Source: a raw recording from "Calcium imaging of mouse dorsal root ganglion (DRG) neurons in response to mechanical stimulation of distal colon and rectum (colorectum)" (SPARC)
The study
The authors image whole dorsal root ganglia (T12 to S1), ex vivo and still connected to the colorectum, to characterize how colorectal sensory neurons respond to mechanical and chemical stimuli and where they lie. VGLUT2-Cre mice crossed with Ai95D express the calcium indicator GCaMP6f (brighter when calcium rises) in VGLUT2 sensory neurons.

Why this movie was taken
It is one of many routine recordings across mice, ganglia and stimuli, not chosen for what it shows. It films the T12 ganglion of a male mouse, 25.8 weeks, zymosan group. The stimulus, inferred from the file name, is probably graded colorectal distension (steps from 15 to 60 mmHg); onset times are not recorded. Top: widefield GCaMP6f fluorescence, reduced in size. Bottom: same field, aligned, each spot's rise over its baseline relative to its surroundings (black none, white 5%), lightly smoothed in space and time. It hides field-wide changes; focus shifts, movement or drifting debris can light it up, and rings or crescents during shifts are probably dust. 175 frames, 0 to 34.8 s, about 0.2 s apart (1 in 12 of 2100 kept), so brief events can be missed. Scale not recorded; the record's frame rate does not fit this file.

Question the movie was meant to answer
Do any neurons in this ganglion change their calcium signal during the recording, and if so which, when and for how long?

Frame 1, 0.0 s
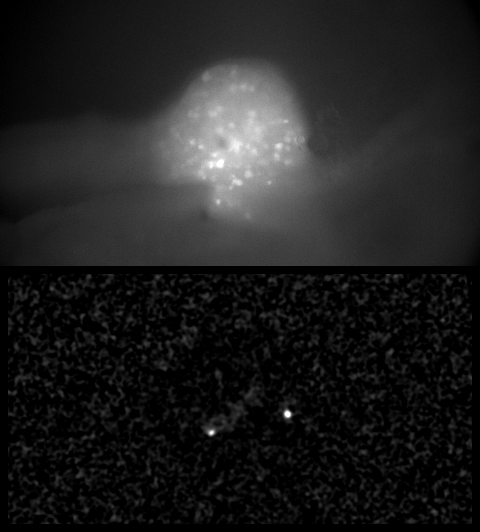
This is a T12 dorsal root ganglion, a cluster of sensory cell bodies whose axons run out to the periphery and in to the spinal cord. VGLUT2 neurons here are glutamatergic afferents, and few at this level would be expected to supply the colorectum: tracing in mice finds only scattered distal-colon neurons at T10 to T12 (PMC11263295). Stretching the gut wall opens mechanically gated channels in their endings. Spikes travel to the ganglion and can invade the soma, where voltage-gated calcium channels open and GCaMP6f brightens. The experiment probably asks which somata respond as distension steps up; zymosan in the mouse colon produces hypersensitivity to distension (PMC3477568).

The ganglion bulges from its nerve trunk, with many round somata shining at different resting levels. That brightness mostly reflects indicator expression, depth and resting calcium, so it does not by itself mean firing. Two compact, soma-sized spots already stand above their own baselines, one in the cell cluster on the ganglion's flank and one in the brightest central-lower group. These two neurons probably hold raised calcium as the recording opens, from spontaneous firing or a stimulus already under way. A faint oblique band leading from the second could be active axons, but scattered light or slight movement could also produce it. Most other neurons show no local rise.

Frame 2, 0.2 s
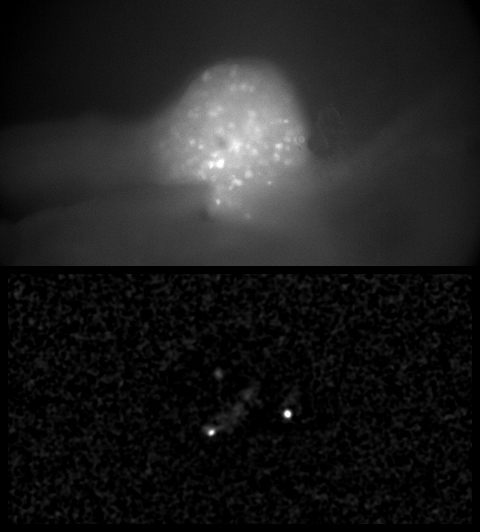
The same two neurons, one on the flank and one beside the bright central-lower group, still hold raised calcium. Their compact signals remain in place and are at least as strong as before. GCaMP6f and somatic calcium usually decay over several tenths of a second or longer, so persistence over 0.2 s does not separate continued firing from the slow tail of an earlier burst.

A third patch, about soma-sized, is clearer among the cells of the upper ganglion. It was already faintly present at the start, so this may be a neuron with a small rise, or simply a weak signal emerging as the background noise drops, as temporal smoothing could cause at the start of the record. It is not yet a secure response.

The oblique band also persists and a fainter haze lies above the flank neuron. Both are too diffuse to assign to axons; out-of-focus cells or slight tissue movement remain plausible. The other neurons show no clear local rise.

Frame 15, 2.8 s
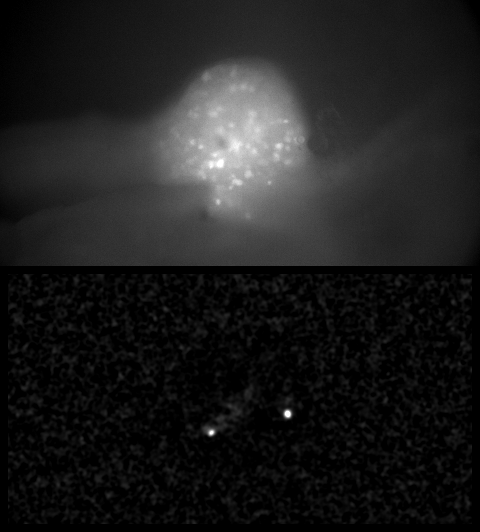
The two bright neurons, on the flank and in the central-lower group, still hold raised calcium nearly 3 s into the recording, with no clear decline in either spot. In lumbosacral ganglia imaged this way, GCaMP6f usually returns to baseline 1 to 2 s after a spike and sums above about 0.5 Hz (PMC6513768), so continued firing is more likely than the tail of one short burst. Slow clearance from a large soma remains possible, and the time scale here is uncertain. No onset is visible, so neither can be tied to distension.

The third, upper patch peaks near 0.4 s, fades over the next second, flickers up weakly near 2.3 s and is close to background by now. A repeated rise in one compact place fits a neuron with a small calcium load and occasional spikes, and makes the earlier suggestion of a signal merely emerging from noise less likely, although slight focus drift could contribute. The oblique band is a little weaker but still diffuse. No additional neuron is clearly recruited.

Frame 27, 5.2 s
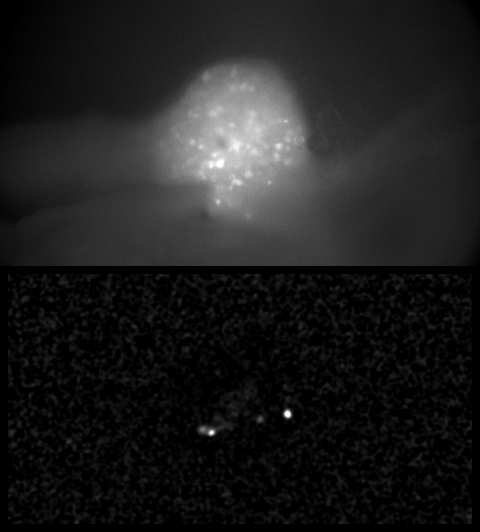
At least one more neuron is probably beginning to raise its calcium, while the two original ones stay high. A second soma-sized patch emerges right beside the central-lower neuron, from about 4.4 s, and is distinct by 5.2 s. Its own centre and gradual rise fit a neighbouring cell building up calcium over several spikes, rather than scattered light from a neighbour whose signal looks steady. A fainter compact patch also appears by 5.2 s between the two original neurons, nearer the flank; it is too new to call a response. The upper patch flickers up again near 4.5 s.

Near-simultaneous starts could reflect a shared input such as a distension step. However, the ganglion jogs by a small fraction of a soma's width at about 4.4 to 5.0 s and settles back, as the oblique band changes shape and the haze above the flank neuron thins, so movement could contribute to the first glimpses. If these are real responses, the patches should stay in place and then decay. The steady original pair still favours sustained calcium entry, within the limits of the display ceiling.

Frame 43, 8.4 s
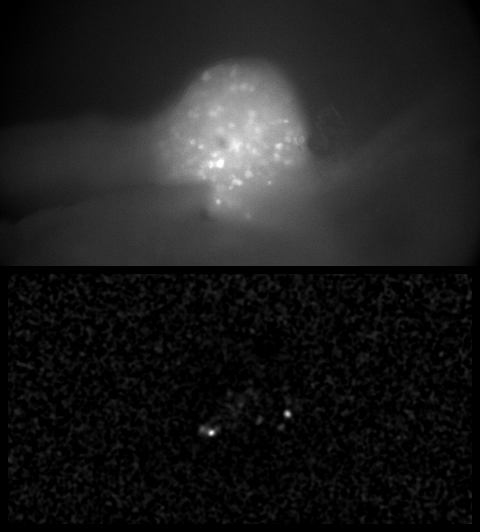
The flank neuron is now losing calcium. Its signal stays near the display ceiling until about 7.8 s, then falls visibly below it by 8.4 s, as expected if firing has slowed or stopped and pumps and exchangers are clearing the soma. The ceiling hid the start of this fall: in the uncapped fluorescence the soma is already sliding by about 6.5 s, has lost roughly a quarter of its rise by 7.8 s and half by 8.4 s. A faint patch appears just beside it as it dims; whether both trends continue will tell if this is a second cell.

The two late patches behave like short responses. The one between the original neurons peaks near 5.7 s and is down to about a third, while the central-lower neuron's neighbour peaks around 6.2 s and has halved. Both keep their places, and the ganglion is still while they fade, so their staggered peaks fit separate cells and not a tissue shift, which strengthens the earlier reading. The central-lower neuron stays high but drifts slowly down, so the original pair no longer behave alike. The diffuse band remains unassigned.

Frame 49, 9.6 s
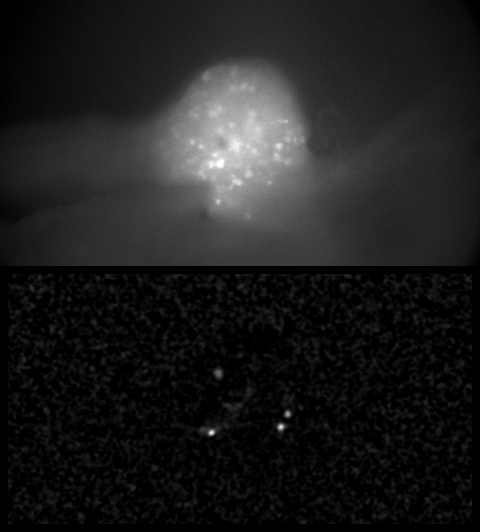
Two neurons are loading calcium, probably from repeated spiking. The faint patch beside the flank neuron stays in place and climbs steadily, fastest after about 9.0 s, until it outshines its neighbour. The upper-ganglion neuron that was faintly raised at the opening returns in the same place, emerging near 8.8 s and reaching a moderate level by about 9.2 s, which it holds. Its recurrence makes a real cell far likelier than noise. Rises over several tenths of a second fit spikes adding calcium faster than the soma clears it, although smoothing blurs the onsets.

The flank neuron falls to a trough at about 9.0 to 9.2 s, still well above baseline, and has begun to climb again by 9.6 s, so calcium entry has resumed. Its neighbour keeps rising through the trough, so two separate cells now explain the pair better than a small shift. The central-lower neuron remains high while its own neighbour's signal shrinks, and the patch between the original pair is gone.

These staggered time courses could reflect different distension thresholds or unrelated spontaneous firing; without stimulus times the two cannot be separated.

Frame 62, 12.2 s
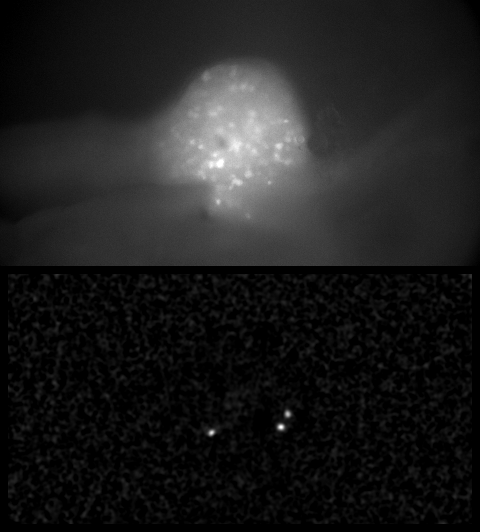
The flank neuron completes a second burst. Its calcium climbs from the 9.0 s trough to the display ceiling by about 10.4 s, starts to fall by about 11.6 s and is clearly reduced by 12.2 s, though still higher than in the trough. A rise of over a second and a fall of under a second fit a run of spikes loading the soma, followed by partial clearance. Its neighbour stays high without mirroring that swing, and the ganglion hardly moves, which further favours two independently active cells over a tissue or focus shift.

The upper-ganglion neuron fades quickly and is down to a trace by 10.8 s, so this response lasted about 2 s. The central-lower neuron remains raised but continues its slow slide, while its own neighbour's residual signal and the oblique band dwindle. Repeated bursting could be spontaneous, or could follow changing gut-wall tension; without pressure timing neither can be preferred.

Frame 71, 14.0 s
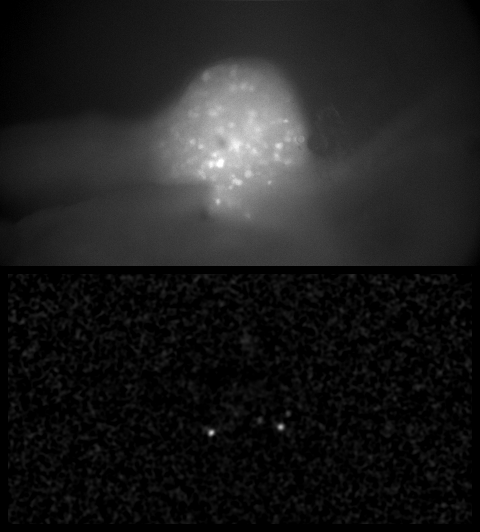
The flank neuron fires a third, smaller burst and then clears most of its calcium. Its signal climbs from 12.2 s to a peak near 12.6 s, a little under 2 s after the middle of the previous one, then falls steeply and is only a faint remnant by 14.0 s. This drop goes well below the trough between its earlier bursts, so calcium entry has probably nearly stopped, leaving pumps, exchangers and mitochondria to empty the soma. The ganglion shifts very slightly at about 12.2 to 12.6 s, which could colour the small rise but not the deep fall that follows while it is still. Two intervals are too few to call the bursting rhythmic.

Its neighbour stays high until about 13.2 s and then declines more slowly, so its drive is probably weakening too. The central-lower neuron remains raised but keeps losing signal slowly, as it has since about 5 s; slow clearance, slowing spikes or gradual focus loss could each do this.

From 13.8 s a faint patch appears between the original pair, where a short response peaked near 5.7 s. It may be the same neuron starting again, but it is too new to count. A diffuse upper-ganglion haze appears alongside it and remains unassigned.

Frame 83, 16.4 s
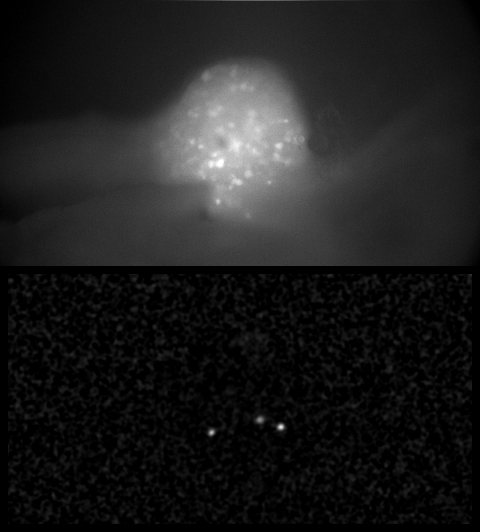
The flank neuron's neighbour starts firing harder again, so its decline before 14.0 s was only a lull, and my reading that its drive was weakening held only briefly. Its calcium climbs from about 14.4 s to near the display ceiling by 15.2 s, then stays high with a slight fall by 16.4 s. Meanwhile the flank neuron loses its last visible rise by about 14.8 s. These opposite courses in adjacent somata are hard to explain by a shared focus change.

The patch between the original pair is now a secure response. It brightens until about 14.8 s, sags by 15.6 s, then climbs to its clearest level at 16.4 s, as expected from two bouts of spikes with partial clearance between them. Its matching place suggests the neuron seen at 5.8 s, active again.

The central-lower neuron remains raised but slightly dimmer, so its calcium entry may be easing. The upper haze stays diffuse and unassigned. Repeated, unsynchronized bouts could be spontaneous or distension-driven.

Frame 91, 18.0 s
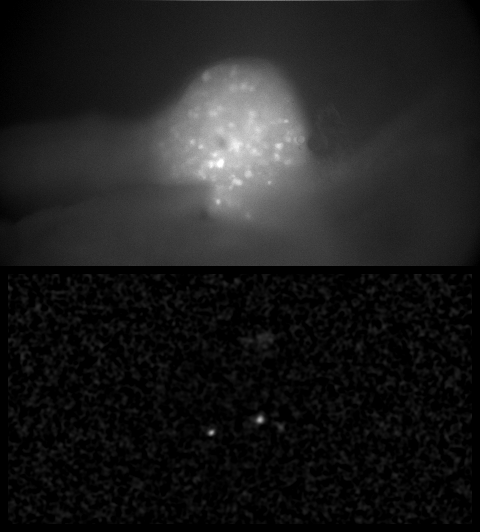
The flank neuron's neighbour has probably stopped firing and is clearing its calcium, ending a bout of about 3 s. Its signal slips slowly until about 17.0 s, then falls fast, leaving a faint remnant by 18.0 s. A fall by more than half in under a second, with no rebound, fits calcium extrusion and uptake combined with GCaMP6f's own off-rate, with little new entry.

The neuron between the original pair goes the other way. It holds a moderate level until about 17.4 s, then climbs to its strongest signal yet at 18.0 s, probably because its spiking has sped up and calcium enters faster than it clears. The central-lower neuron stays raised and nearly steady, so a general loss of focus does not explain the neighbour's fall.

The upper-ganglion haze becomes patchier and slightly stronger after 17.4 s. It is still broader than one soma, so deep, out-of-focus neurons or a slight tissue shift remain possible. This hand-over between cells does not suggest one shared, simultaneous drive.

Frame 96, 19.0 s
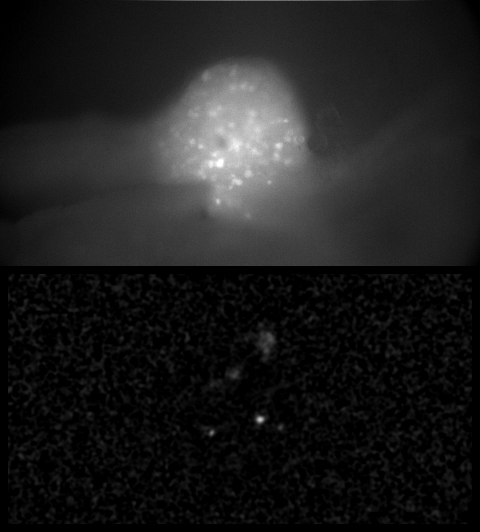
The central-lower neuron starts to lose calcium quickly after a slow decline lasting many seconds. Its signal begins to drop at about 18.2 s and is still falling at 19.0 s, when about two thirds of its level at 18.0 s remains, as expected if spiking has slowed and extrusion now outpaces entry. The ganglion shifts by a small fraction of a soma's width at 18.4 to 18.8 s, however, and a faint wing appears beside the cell, so movement could exaggerate the drop.

The neuron between the original pair rises slightly further through the same shift, so its firing probably continues. This argues against a general loss of focus. The flank neuron's neighbour keeps a weak residual signal instead of clearing completely, which may reflect slow clearance or sparse spikes.

The upper-ganglion haze brightens most between 18.2 and 18.6 s, and a second diffuse patch emerges between it and the lower cells from about 18.2 s. Deep, out-of-focus neurons loading calcium would look like this. But both are broader than the active somata and brighten just as the tissue moves, so displacement or a focus change is at least as likely; neither counts as a secure response.

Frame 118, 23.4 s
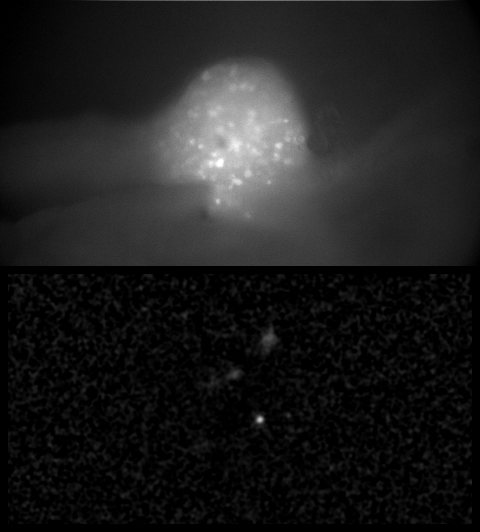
The central-lower neuron has lost almost all the visible signal it had held since the recording opened. It drops to a weak level by 19.8 s, lingers there with small fluctuations until about 22.2 s, then sinks into the background by 23.4 s. The soma's own fluorescence is still edging down, so it may not be fully at rest. The fall continues while the ganglion stays still from 19 to 23 s, and other bright somata dim far less, so a real loss of calcium is now more likely than a shift or bleaching. The slow tail could be sparse spiking or slow extrusion.

The flank neuron's neighbour rebounds from about 19.2 s to a peak near 19.6 s, reaching almost half its earlier height, probably on a short run of spikes, and is nearly lost by 22.8 s. The neuron between the original pair climbs to its strongest level around 19.8 s and stays strongly raised, so its firing probably continues, and a general loss of focus cannot explain the others' silence.

The upper haze persists, while the second diffuse patch weakens after about 19 s and recovers, elongated, by 23.4 s; neither resolves into a soma.

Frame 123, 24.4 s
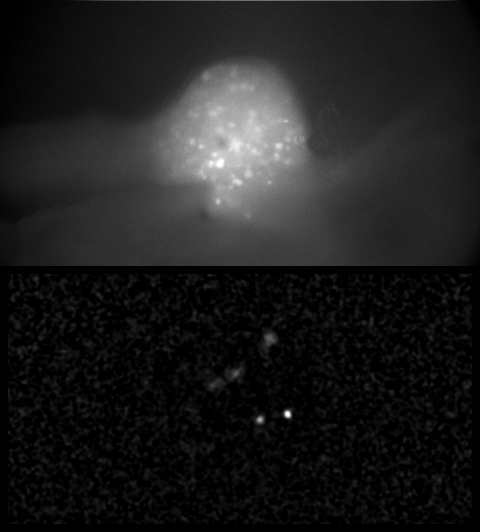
The flank neuron fires again after about 9 s of quiet, switching on abruptly. Its soma is just above background at 23.4 s, clear at 23.6 s, and at or near the display ceiling from 24.0 to 24.4 s. The signal sits on the spot the flank neuron occupied earlier and well away from its neighbour's, so this is the same cell. The rise, within about 0.6 s, is faster than most earlier ones and fits calcium entering through voltage-gated channels faster than it clears. It need not be a dense run: in lumbosacral ganglia a single spike raised GCaMP6f by more than 3% (PMC6513768), so a few could do this.

The ganglion slips back slightly at 23.4 to 23.8 s, but a soma-sized rise of about 11% with no match in nearby bright somata is too large and too local for that shift. A gut contraction tugging the nerve could in principle cause both. The neuron between the original pair dims modestly over the same second, so its firing may be easing.

The upper haze becomes rounder and the elongated patch separates into two blobs. This makes out-of-focus neurons somewhat more plausible, but tissue movement is not excluded.

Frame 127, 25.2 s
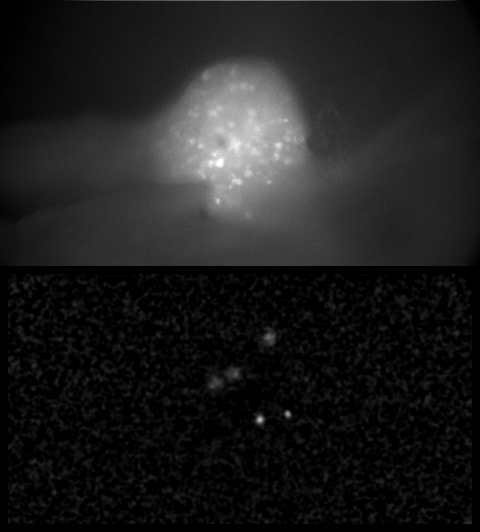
The flank neuron has probably paused its run of spikes and is clearing calcium. Its soma stays near the display ceiling until about 24.6 s, then dims steadily and has lost roughly half its visible signal by 25.2 s. With little new entry, pumps, exchangers and mitochondrial uptake, along with GCaMP6f's own off-rate, would produce such a fall. The fast rise, peak of about half a second and prompt decline fit one brief burst, unlike the sustained signal this cell held at the opening. The ganglion makes one of its larger shifts from about 24.8 s, still only a fraction of a soma's width, so movement could deepen the dimming.

The neuron between the original pair brightens very slightly through that shift, so the easing at 24.4 s was only a brief dip in a continuing response, and a field-wide focus loss does not explain the flank decay.

The upper haze and the two blobs hold their places. Their persistence is compatible with deep, out-of-focus neurons, but neither shows a soma-like outline or a clear time course.

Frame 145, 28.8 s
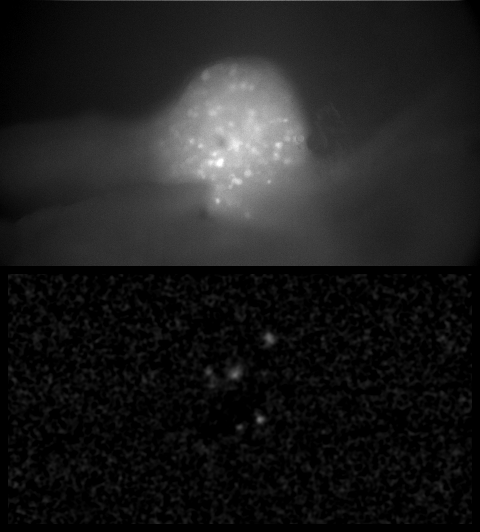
The flank neuron fires a second burst straight after the first. Its soma climbs from 25.4 s, is back near the display ceiling by 25.8 to 26.4 s, then dims progressively and is almost lost by 28.8 s. The ganglion has nearly settled during this rebound, so a fresh run of spikes adding calcium to what remained is the best reading, and the fall of about 2 s fits extrusion and uptake with little new entry.

The neuron between the original pair stays raised but is dimmer by 28.8 s, so its firing is probably easing. On its side toward the central-lower group a small patch builds slowly from about 27 s and is clear by 28.6 s. Beyond the central-lower group a compact spot rises from about 26.4 s, peaks near 27.8 s and is gone by 28.8 s, as expected of one weak, short response. The central-lower soma itself dims a little further until about 27 s, so it had not been fully at rest.

The inner of the two upper blobs brightens while the outer breaks up, leaving a small compact centre at its edge from about 27 to 29 s. Separate neurons could do this, as could slight tissue movement; the upper haze persists.

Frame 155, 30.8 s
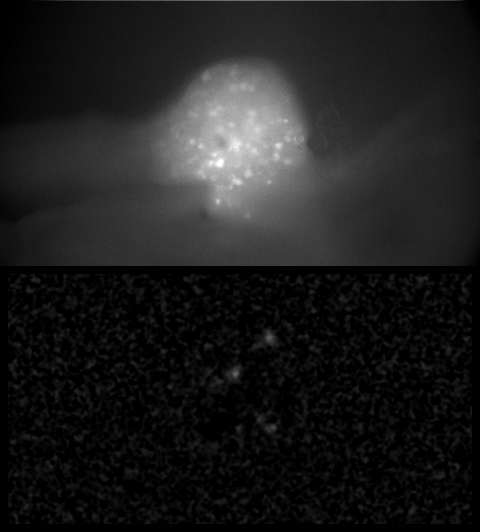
The neuron between the original pair is probably ending its long bout of firing. Its calcium falls gradually through 29.4 s and is only a faint remnant by 30.8 s, so extrusion and uptake now outpace entry, as the dimming at 28.8 s suggested. The small patch beside it peaks near 30.2 s in the same place and has halved by 30.8 s. A course of some 3 to 4 s, starting before the latest tissue movement, fits a weak response in a separate neuron.

A second neighbour, on its flank side, emerges around 30.0 s and holds a modest signal at 30.8 s. All three centres are briefly visible together, which favours another cell loading calcium. But the ganglion slides back at 29.6 to 30.2 s, just as this signal starts, so the shift is not excluded.

A compact spot beside the upper haze appears at 29.6 s, peaks at 29.8 s and fades by 30.8 s, possibly one brief burst; it begins just as the ganglion starts to move. The haze and inner blob persist while the outer blob is mostly lost, so field-wide defocus is unlikely. The flank neuron and its original neighbour stay quiet.

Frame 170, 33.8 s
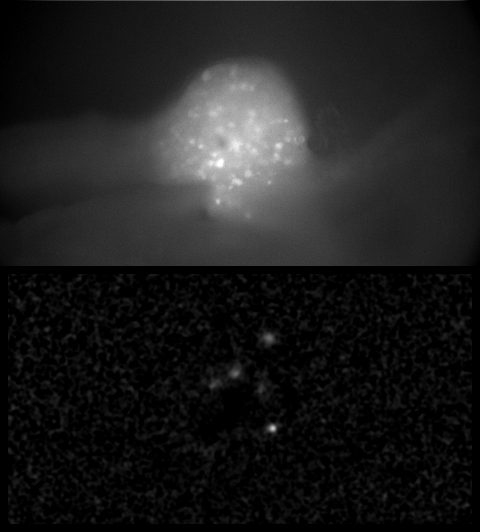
The second neighbour, on the flank side of the neuron between the original pair, is now a secure response, probably firing in two bouts. Its calcium jumps between 30.8 and 31.4 s, sags from about 31.8 s to a trough at 32.8 to 33.0 s, then climbs back to its earlier peak level by 33.8 s and is still rising. This fits spikes loading the soma, partial clearance, then a fresh run. Its compact signal keeps its place after the remnant of the neuron between the pair vanishes by about 32.4 s, and the ganglion is almost motionless throughout, so separate activity is now much likelier than a shift. The flank and central-lower neurons stay quiet, so this late activation is not shared by the ganglion's earlier responders.

The upper haze, now rounder, and the inner blob persist. The outer blob returns weakly by 33.8 s, and a new diffuse patch grows below the haze from about 32.8 s. With no further sideways shift, deep neurons become a somewhat better explanation for the new patch, but a slow focus change is not excluded.

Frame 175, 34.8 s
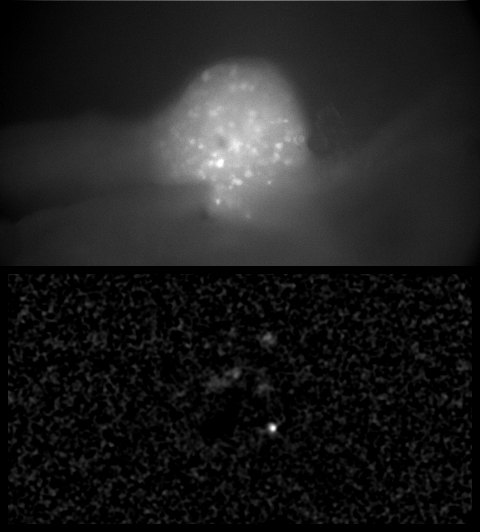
The second neighbour, on the flank side of the neuron between the original pair, is still loading calcium as the recording ends. Its signal climbs further from 33.8 s, is at or near the display ceiling by about 34.4 s and stays there, so spikes are probably still adding calcium faster than the soma clears it. This second bout is stronger than the first, but its peak and duration are cut off. The original pair and the other flank cells show no new rise.

The upper haze weakens, and the inner blob dims and merges with the outer one. Both remain diffuse, and noise rises in the last frame, probably because smoothing runs out of later frames, so neither becomes a secure response.

Overall, a handful of neurons change their calcium, in bouts from about a second to more than ten seconds, staggered rather than together. Different distension thresholds or spontaneous firing could explain this; without pressure timing, neither can be chosen.

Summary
VGLUT2 sensory neurons carry spikes from peripheral endings past their somata in this T12 ganglion. Spikes that invade a soma open voltage-gated calcium channels, so GCaMP6f brightens; extrusion and uptake then lower calcium. A small, changing set of neurons did this while most stayed quiet.

The flank and central-lower neurons were already raised at 0 s. The flank neuron dipped at 9 s, peaked again near 11 and 12.6 s, fell silent by 14.8 s, and fired two more bursts near 24.2 and 26.0 s. Its neighbour was active from about 8 to 18 s, with a rebound near 19.6 s. The central-lower neuron slid slowly from about 5 s, dropped from 18.2 s and was nearly lost by 23.4 s. The neuron between them responded near 5.7 s, then from 13.8 to about 31 s. An upper-ganglion neuron glowed briefly at the opening and again at 8.8 to 10.8 s. A last neuron started near 30 s and was still raised at the end. Repeated spiking is inferred, not recorded; in lumbosacral ganglia one spike raised GCaMP6f by over 3% and recovery took 1 to 2 s (PMC6513768), so a few spikes could make the shorter bouts.

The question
Yes, in part. Seven neurons change securely: the flank neuron (0–14.8 s, again 23.4–28.8 s), its neighbour (about 8–22.8 s), the central-lower neuron (0–23.4 s, with a trace to about 27 s), its own neighbour (4.4 to about 11 s), the neuron between (about 5–9 s and 13.8–31 s), the upper-ganglion neuron (0–1.5 s and 8.8–10.8 s, weak flickers between) and the last one (30 s to the end). Three weaker, compact spots are probable: one beside the neuron between (27–31 s), one beyond the central-lower group (26.4–28.8 s) and one beside the upper haze (29.6–30.8 s); each matches a place that is active in another recording of this ganglion. The frames at 0.0, 8.4, 18.0, 25.2 and 34.8 s show the turnover.

Three onsets and one ending fall outside the recording. The 5% ceiling hides peaks: uncapped, the flank neuron starts about 15% above its quiet level. All times are uncertain. A published protocol with this kind of preparation used 100 frames/s and 5 s pressure steps (PMC6513768); at that rate these 2100 frames would span 21 s and every duration would shrink to about 60%. Whether distension caused any response is not answered.

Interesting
1. The flank neuron's peaks come a little under 2 s apart in two episodes separated by about 9 s of silence. This could be intrinsic bursting or rhythmic gut-wall tension. The ganglion itself makes small shifts at about 23.4 and 24.8 s, as the second episode starts and dips, so a contraction might tug the nerve and excite the ending, or movement may shape the dip. Confidence is low, with so few intervals. Align full-rate traces with pressure and displacement, then repeat with the nerve cut or the endings silenced.

2. Nearby neurons take turns: the flank neuron fades as its neighbour stays high, and the last neuron starts as the one between the original pair ends. Different thresholds or receptive fields could explain this, as could chance. I am fairly sure of the sequence, not of any link. A cell at the last neuron's place is also active in a mucosal-shear recording of this ganglion, where the flank neuron and its neighbour stay quiet, so the cells may differ in what drives them. Repeat identical pressure and shear stimuli and see whether the order returns; shuffled traces would test chance.

3. Broad upper-ganglion patches persist from about 18 s to the end, possibly deep neurons holding calcium. Two brighten as the ganglion shifts at 18.4 s, which suggests movement, yet they do not fade when it slips back at 23.4 and 29.6 s, and weaker activity recurs at the haze's place in other recordings. Confidence is low, because a lasting focus change fits too. Confocal or two-photon imaging with a calcium-independent reference marker would separate these.

